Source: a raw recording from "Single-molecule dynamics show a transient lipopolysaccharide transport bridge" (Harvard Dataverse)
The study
The authors film bacteria (inferred to be live Escherichia coli) by single-molecule TIRF microscopy, with one subunit of the machine (LptA, B, C, D or E) dye-labelled. By general knowledge, these proteins carry LPS from the inner to the outer membrane. The collection covers different subunits, arabinose-induced LptC variants or fusion, and LpxC inhibition, with controls.

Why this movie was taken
It is one of several recordings of labelled LptB (grey), the cytoplasmic ATPase of the inner-membrane complex, in cells carrying an arabinose-inducible LptC-LptA fusion. The file name indicates induction (concentration unknown); uninduced controls exist. The subunit is inferred from strain numbers; tag and dye are unknown. Frames are 0.50 s apart, 0 to 74.8 s: the first 150 of 400. No stimulus is recorded during filming. The view is a spot-rich 30.7 µm crop, 0.080 µm per pixel, smoothed and background-subtracted, with its own fixed contrast, so brightness and spot counts cannot be compared between movies. Cell outlines are not shown. Spots may vanish by bleaching, blinking or leaving the lit zone; some may be dye on the glass. The brightest saturate.

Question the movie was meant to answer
How long do labelled LptB spots stay visible, and do they move, when the LptC-LptA fusion is induced?

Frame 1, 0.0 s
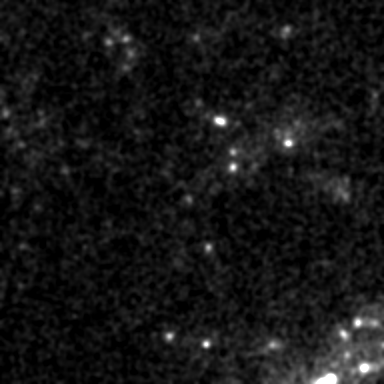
The LPS transport machine spans the envelope of these bacteria, and the labelled part, LptB, sits on its cytoplasmic side. From other work, two LptB subunits hydrolyse ATP to drive LptF and LptG, which extract LPS from the inner membrane and pass it through LptC to a periplasmic bridge of LptA, and on to LptD-LptE in the outer membrane. An LptB whose complex is joined to a bridge should be tethered to both membranes and nearly stationary, whereas an unbridged complex should diffuse within the inner membrane. Inducing the LptC-LptA fusion covalently links two of the parts, so the movie asks whether LptB then stays put, and for how long.

At the start, some LptB is concentrated in compact, well-separated spots, as expected for molecules that barely move during one exposure. Others lie in tight groups or in fainter haze, which may be moving LptB, out-of-focus LptB or cell background. One crowded area holds several spots and a saturated patch, probably many labelled molecules or an aggregate. Spots differ in brightness, perhaps because a complex can carry one or two labelled LptB copies, or because depth differs. One frame cannot separate bridged complexes from dye on the glass; persistence and movement must be followed.

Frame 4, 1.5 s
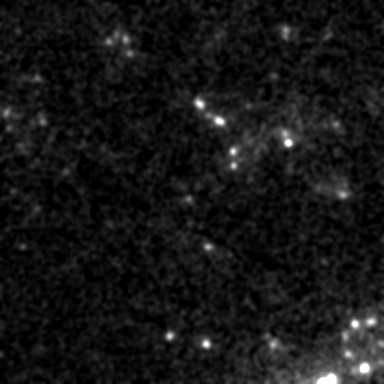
Much of the LptB stays put over these 1.5 s, while some of it changes state. The isolated bright spots and the close pair keep their places to within roughly a tenth of a micrometre. A complex diffusing freely in the inner membrane would probably wander several times farther, so this fits LptB held by a bridge, although dye on the glass would look the same.

Elsewhere, LptB becomes concentrated where there was only faint signal. About 2 µm from the brightest isolated spot, a focus strengthens at 1.0 s and again at 1.5 s without shifting. Another appears beside a steady spot at 0.5 s, then persists more dimly. A diffuse patch sharpens at one edge, blurs and sharpens again, as expected if mobile LptB pauses there briefly. These may be diffusing complexes being captured, but dye blinking or movement into the lit zone could also explain them; the first site already had weak signal at the start, which favours recovery or refocusing there.

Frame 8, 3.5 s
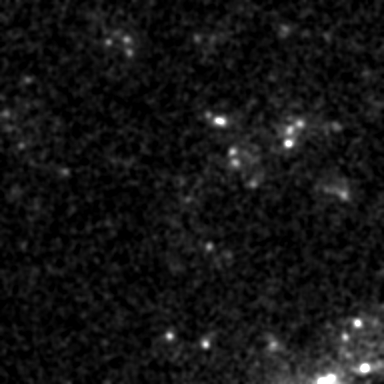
The labelled LptB now shows three behaviours: holding, creeping and disappearing. Several spots stay within about 0.1 µm for the whole 3.5 s. In one close pair, however, one LptB spot creeps about 0.3 µm toward its steady partner over 2 s. The partner rules out stage drift, and the steady shift argues against dye fixed to the glass. This is probably a complex that is tethered but slowly moving, although overlapping emitters could shift its apparent centre.

The focus that appeared at 1.0 s about 2 µm from the brightest spot was a short stay, not a lasting capture. It is brightest at 1.5 s, stretches and shifts by roughly 0.3 µm by 2.5 s, and is gone at 3.5 s, while the brightest LptB stays in place. A spot in the crowded area also fades out by 2.5 to 3.0 s. The stretching and shift could mean LptB loosening from its site and diffusing away, but blinking or bleaching of two close dyes would look similar.

Signal also arrives: a focus appears at 2.0 s, is lost at 3.0 s and faintly returns, suggesting blinking or brief visits. At 3.5 s a new spot joins a steady one; whether it is captured depends on how long it lasts.

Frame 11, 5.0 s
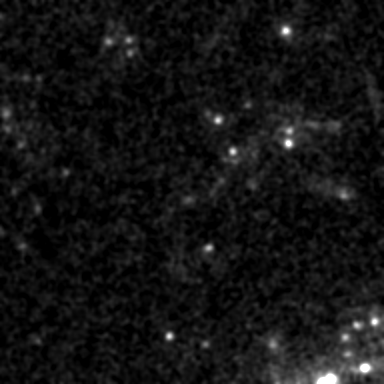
LptB is exchanging between held and mobile states, or its dyes are switching on and off. A site below one close pair, where a focus had flickered at 2.0 to 3.5 s, sharpens at 4.0 s, holds through 4.5 s and is faint again at 5.0 s, a visit of about 1 s that would fit brief capture and release. Far from the crowd, diffuse signal condenses into a bright LptB spot at 4.5 s and stays put at 5.0 s, as if a wandering complex had been caught, though refocusing is possible.

Beside the steadiest spot, two LptB foci blur together at 4.0 s, with faint streaks 2 to 3 µm long nearby, about a cell length. A membrane complex would cover only about 0.5 to 1 µm in half a second at the 0.13 to 0.4 µm²/s measured for other inner-membrane proteins (PMC4276291), so the streaks probably come from several mobile LptB in one cell. One focus re-forms near its old place by 5.0 s, so its disappearance was not permanent bleaching if it is the same molecule.

Elsewhere, one spot of a pair and an isolated spot dim abruptly between 4.5 and 5.0 s. The brightest isolated focus, elongated until 4.0 s, is round at 4.5 s, as if one of two neighbouring LptB had gone dark. Bleaching, blinking or release would all suit these losses. Several others still hold their positions.

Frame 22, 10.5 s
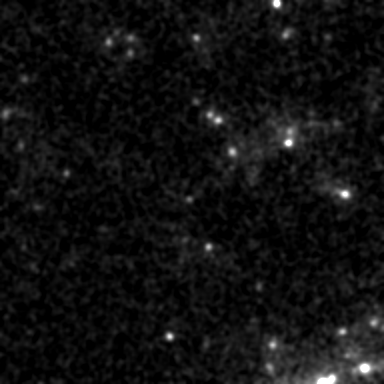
LptB repeatedly stops at favoured places and goes dark or leaves again, while a held population stays put. In a diffuse patch about 4 to 5 µm from the steadiest spot, LptB collects at one end at 5.5 to 6.0 s, loses compactness by 7.0 s, condenses at the same end at 8.5 s, spreads at 9.0 s and is compact again from 9.5 to 10.5 s. At 8.0 s only a streak about 3 µm long is left. That is too far for one membrane complex to travel in a frame, and the patch gives about as much light as in neighbouring frames without a clear focus, so the streak is probably a standing pool of mobile LptB that shows up when the focus is off. The end could be a bridge or a pole, and the same molecule need not return.

The LptB that condensed far from the crowd at 4.5 s was also a brief stop: it is dim by 6.0 s and refocuses on and off. A shorter faint line joins the steady spot of one pair at 8.0 s, and a focus along it is bright at 9.5 s but faint at 10.5 s.

Other LptB arrives and lasts. A very bright focus lights up at the field's edge between 6.0 and 6.5 s and stays, and a weaker one holds from 7.0 s. Two bright spots in the crowd vanish by 7.0 s; one site is reoccupied at 8.5 s. Several isolated spots barely move throughout, as tethered LptB or dye on glass would.

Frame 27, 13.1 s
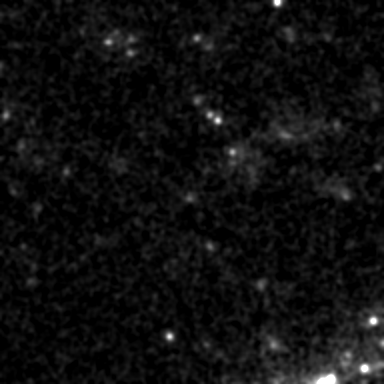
Two LptB sites lose their compact signal, one after a long hold and one after a short stop, and mobile-looking haze remains at both. At the first, a bright focus in place since the start and a weaker neighbour about 1 µm away are distinct through 11.5 s. They draw together at 12.0 s and the bright one is gone at 12.6 s. By 13.1 s a faint arc several micrometres long lies there, probably a pool of mobile LptB in that cell. The haze was already present and does not brighten when the focus goes; the summed light of the area falls instead, so bleaching of the held dye explains the loss better than release into the same lit membrane, although escape from the lit zone is possible. At the second, the focus that had been compact since 9.5 s weakens from 12.0 s into an elongated patch.

These losses are local, since the nearby close pair keeps both positions and stays bright. Its third neighbour brightens from 11.5 to 12.6 s, then blurs and dims, like another short stop or a blink. In the crowd, one site brightens at 12.0 s and holds to 13.1 s while a neighbour fades. Held LptB thus has mixed lifetimes even under induction.

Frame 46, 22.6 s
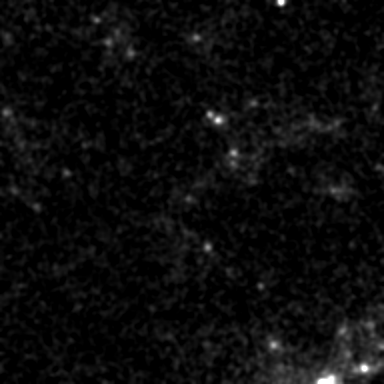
Held LptB survives at some sites while mobile LptB keeps visiting others, so the tethered pool turns over unevenly. Both members of the close pair keep their places through 22.6 s. Their third neighbour, which I called a short stop or blink, is bright again at 14.6 s, creeps about 0.5 µm toward the pair by 16.1 s, creeps back by 18.1 s as it dims, and is gone by 18.6 s. The smooth path out and back, beside a fixed pair, suggests LptB moving in a confined area more than successive molecules stopping at nearby points.

The bright isolated LptB spot falls to roughly a fifth of its signal between 13.6 and 14.1 s without moving, and a faint remainder stays to 22.6 s. A sudden partial loss at one place favours bleaching or blinking of one of several dyes, as a complex with more than one labelled LptB could show, over release of the whole complex. Elsewhere, a focus seen at 16.1 and 18.1 s, about 0.5 µm from where LptB condensed at 4.5 s, is lost by 19.1 s, whereas others still hold. Beside a steady spot, a companion about 0.9 µm away fades and returns, fitting repeated stops or blinking.

At the two sites that lost their foci, LptB haze continues to reshape over several micrometres; the second site briefly refocuses at 14.6 s. Mobile LptB therefore persists despite induction.

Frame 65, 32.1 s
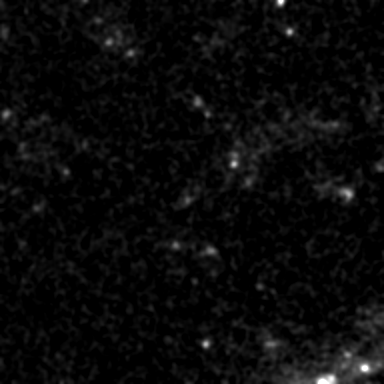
LptB comes and goes at individual sites, so some fixed positions gain or regain a compact signal while others lose theirs. Two foci become clear by 24.1 s and keep their places through 32.1 s. One of them is new. The brighter one lies where an isolated spot dimmed at 5.0 s and left only a faint remainder, so dye recovery or a second LptB at the old site fits as well as fresh capture by a bridge. Far from the crowd, LptB is also back by 28.1 s near the site visited at 4.5 and 16.1 s, and stays to 32.1 s.

The close pair, steady until now, loses its brighter LptB between 24.6 and 25.1 s. The survivor then wanders about 0.4 µm by 29.1 s and dims, while other spots stay fixed, so this LptB is confined rather than rigidly held. At 30.6 s three foci about 1 µm apart lie in a row there; two remain at 32.1 s. This suggests complexes stopping at successive points along one cell. In the other pair, the brighter signal switches between 27.1 and 29.1 s to the site about 0.9 µm away, through blinking or exchange.

LptB haze persists along a curved band, with one focus lasting only from 28.6 to 29.6 s, and an elongated patch refocuses at one end at 32.1 s, so unbridged LptB probably remains mobile.

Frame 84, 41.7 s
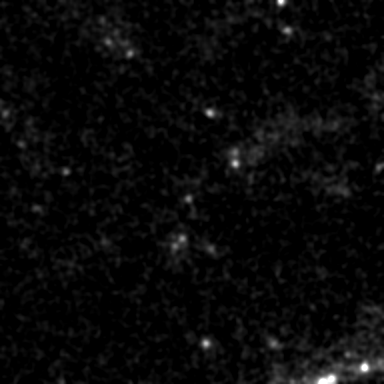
Mobile LptB is still stopping only briefly at some sites, while other LptB stays held. In the row of foci noted at 30.6 s, a focus about 1.8 µm beyond the middle one is brightest at 33.6 s and has faded by 34.6 s. The middle focus dims meanwhile but does not vanish, shifts about 0.3 µm, and is bright in every frame from 35.1 to 41.7 s. Both shine together at 33.1 and 34.1 s, so at least two LptB are present, and the change need not be one complex moving along the cell.

Along the curved band, LptB foci appear at different points at 37.1 and 38.7 s, then give way to haze by 41.7 s; its far end is revisited several times. The elongated patch that refocused at 32.1 s disperses by 33.6 s, so that stop was brief. A spot far brighter than the held foci outside the crowd shines at one fixed point for about 1 s, from 38.7 to 39.7 s, with nothing there before or after. Its brightness, sudden start and lack of movement suit dye or debris touching the glass better than a bridged complex.

By contrast, the pair beside the band keeps both positions throughout, fitting bridged LptB or fixed dye. Near the crowd, a focus brightens from 33.1 s and fades after 38.7 s, giving an intermediate stay of about 5 s.

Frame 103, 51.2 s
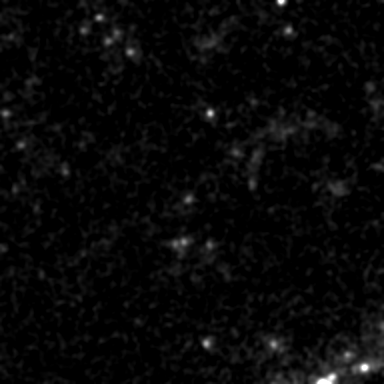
LptB continues to turn over site by site, with one long hold ending while shorter stops begin elsewhere. In the pair beside the curved band, the brighter LptB is still in place at 44.2 s but gone by 44.7 s, while its partner about 1 µm away remains, dimmer, to 51.2 s. The local loss without visible drift suits bleaching or release; haze already lay beside it, so the haze cannot decide between them.

Just beyond the band, a focus appears by 46.2 s, is brightest at 46.7 to 47.7 s, and flickers until it has almost gone at 51.2 s, an intermediate stay or several short ones. LptB in the band itself stays mobile: its foci and haze keep rearranging, and at 51.2 s a streak about 3 µm long lies across its near end. That part of the band is no brighter overall than before, so the streak is probably its standing pool of mobile LptB rather than one complex crossing the cell.

In the cluster farthest from the crowd, an LptB focus sharpens by 44.7 s and holds to 51.2 s, and another is clear at 51.2 s, fitting capture or dye recovery. Several isolated spots remain fixed, so bridged LptB or dye on glass still persists.

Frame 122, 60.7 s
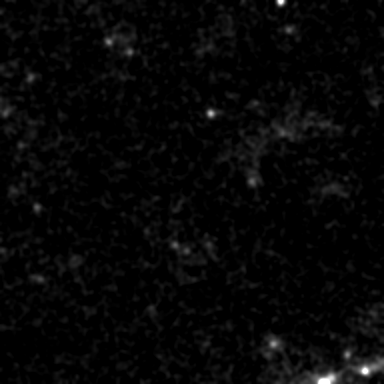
LptB makes one clear new stop at the surviving site of the pair beside the curved band, then is lost there, while several older holds end elsewhere. The survivor, dim and steady to 52.2 s, is joined or replaced by much brighter LptB whose centre lies about 0.4 µm away at 53.2 s. This focus shifts about 0.3 µm relative to a steady neighbour between 54.2 and 56.2 s, stays within roughly 0.1 µm until 59.2 s, then fades and is gone at 60.7 s. A second complex stopping beside the first fits the jump in brightness and position; the loss could be release or bleaching. The separate focus just beyond the band, almost gone at 51.2 s, is bright again at 51.7 s and fades by about 55 s, so that site was revisited or its dye blinks.

In the band, LptB repeatedly refocuses at one end (51.2, 56.2 to 57.7 and 59.7 to 60.7 s, brightest at 60.2 s), with haze between visits, so that end is probably a favoured stop or a pole.

In the far cluster, two foci are gone by about 53 s, a third flickers on until about 57 s, and two others remain. Two dim LptB foci fixed since the start go dark at 59.2 to 60.2 s, after holds of about 59 s, and an isolated LptB near the crowd disappears between 56.7 and 57.7 s without obvious haze, favouring bleaching. Other isolated spots still hold.

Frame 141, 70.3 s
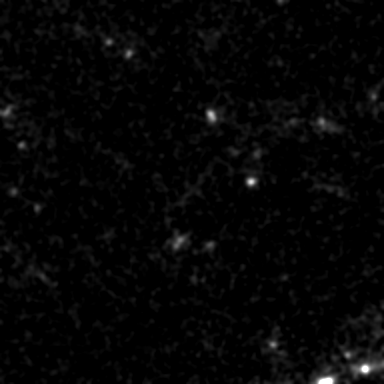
LptB is again caught at the favoured end of the curved band, after one false start. The dim focus there is lost by 62.2 s, with only haze until 66.8 s. A compact focus appears at 67.3 s, is nearly gone at 67.8 s, returns at 68.3 s, shifts roughly 0.2 µm as it brightens by 68.8 s, and keeps its place to 70.3 s. A bridge capturing a roaming complex would do this, although a slow region at a cell pole or a blinking dye could too. Haze and changing foci persist elsewhere in the band, so not all its LptB is caught.

The steady isolated LptB near the band holds through 69.8 s, then becomes elongated at 70.3 s, probably because a second labelled molecule has stopped within a few tenths of a micrometre.

Two long stays end. Far from the band, LptB that had occupied nearly the same point since about 30 s, with dimmer spells, brightens once more at 61.2 to 64.3 s and is gone by 67.8 s. At the field's edge, the very bright focus that arrived at 6.5 s drops suddenly between 63.3 and 63.8 s after about 57 s, just after shifting slightly; weaker, fluctuating signal remains. It is bright enough to be several dyes or an aggregate. The two remaining foci in the far cluster still hold, fitting tethered LptB or fixed dye.

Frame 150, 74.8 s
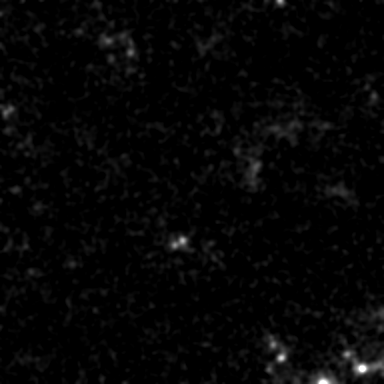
LptB is lost again at the favoured end of the curved band, so its last unbroken stop there was only about 2 s. Its bright focus is gone by 70.8 s, leaving an elongated streak, a dimmer focus forms about 0.8 µm away at 72.3 s, and mostly haze remains afterward. A similar streak was there before the stop, and it does not brighten when the focus goes, so bleaching that exposes a pool of mobile LptB fits as well as release. LptB at the band's other end brightens at 70.8 s and again at 72.3 s and is gone by 72.8 s, another brief stop.

The steady isolated LptB near the band resolves from a companion about 1.4 µm away at 71.3 s. Both are gone by 74.3 s, ending a hold of about 39 s through release or bleaching.

Meanwhile, a central patch resolves into two LptB foci about 0.7 µm apart that persist from 71.8 s, and near the crowd a focus appears at 73.3 s and is brightest about 0.7 µm away at 74.8 s, as a moving LptB or two neighbouring ones would look. Under induction, then, LptB stays range from about a second to tens of seconds, with bleaching and dye on glass still limiting what the longest and the lost ones mean.

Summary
LptB is the cytoplasmic ATPase that, from other work, powers LPS extraction from the inner membrane and its delivery across an LptA bridge. A complex joined to a bridge should be held still, whereas an unbridged one should diffuse; another transenvelope link is known to restrict its inner-membrane partner in this way (PMC5852019). Fixed foci and mobile-looking haze both appear throughout this movie, despite the induced LptC-LptA fusion. At 0 s LptB sits in discrete foci and faint haze. In one patch a focus comes and goes at the same end (off at 8.0 s, on at 8.5 s, off at 9.0 s, on from 9.5 to 12.0 s). A bright focus held from the start is lost at 12.6 s without any rise in the haze around it, while others appear by 24.1 s and last at least 8 s. One end of a curved band is revisited repeatedly, most firmly from 68.3 to 70.3 s. By 74.8 s fewer compact foci remain, but haze and a few held spots persist, fitting gradual bleaching plus continuing exchange.

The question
The movie answers this partly. LptB spots last from about 1 s (4.0 to 4.5 s), through about 5 s (33.1 to 38.7 s), to tens of seconds: one isolated focus holds for about 39 s before its loss at 73.8 to 74.3 s, and two fixed since the start go dark at about 59 s. A very bright edge focus stays from 6.5 to 63.3 s but may be an aggregate. Many held spots stay within about 0.1 µm and a few creep 0.3 to 0.5 µm. The 3 µm streaks (8.0, 51.2 and 71.3 s) are too long for one membrane complex in a single frame at known inner-membrane diffusion rates (0.13 to 0.4 µm²/s, PMC4276291), so they more likely show a pool of mobile LptB, possibly including LptB not bound to its membrane partners. Two uninduced recordings also contain both held and brief spots. In a simple tracking comparison the share of spots lasting at least 5 s overlapped (18 to 26% in four induced recordings, 13 to 24% in two uninduced), and spot density and brightness differ, so no effect of the fusion can be claimed here. Bleaching, blinking and dye on glass prevent true bridge lifetimes from being read.

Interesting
1. LptB returns to particular places, notably the end of the curved band and a site far from the crowd that is visited at 4.5 and 16.1 s and then occupied almost continuously from about 30 to 67 s. These could be outer-membrane LptD-LptE sites able to capture successive complexes, or slow zones at cell poles. The returns are fairly clear, their cause is not. Two-colour imaging of LptB and LptD with cell outlines would test this.

2. Some LptB foci sit about 0.7 to 1 µm apart. One of the central two holds from 23.6 to 74.8 s while its neighbour comes and goes, and another pair's brighter member switches between 27.1 and 29.1 s. LptB could be hopping between neighbouring bridge sites in one cell. My confidence is low, because blinking of separate dyes fits too. Faster tracking with sparse labelling would help.

3. A few LptB foci creep while their neighbours stay fixed: one moves about 0.3 µm toward a steady partner (1.5 to 3.5 s), and another goes about 0.5 µm out and back (14.6 to 18.1 s). They might be bridged complexes moving within a confined area with their outer-membrane partner. My confidence is moderate for the motion and low for the cause, since overlapping emitters can mimic part of it. Comparing it with LptD motion, and with LptB when LptD is depleted, would test the idea.

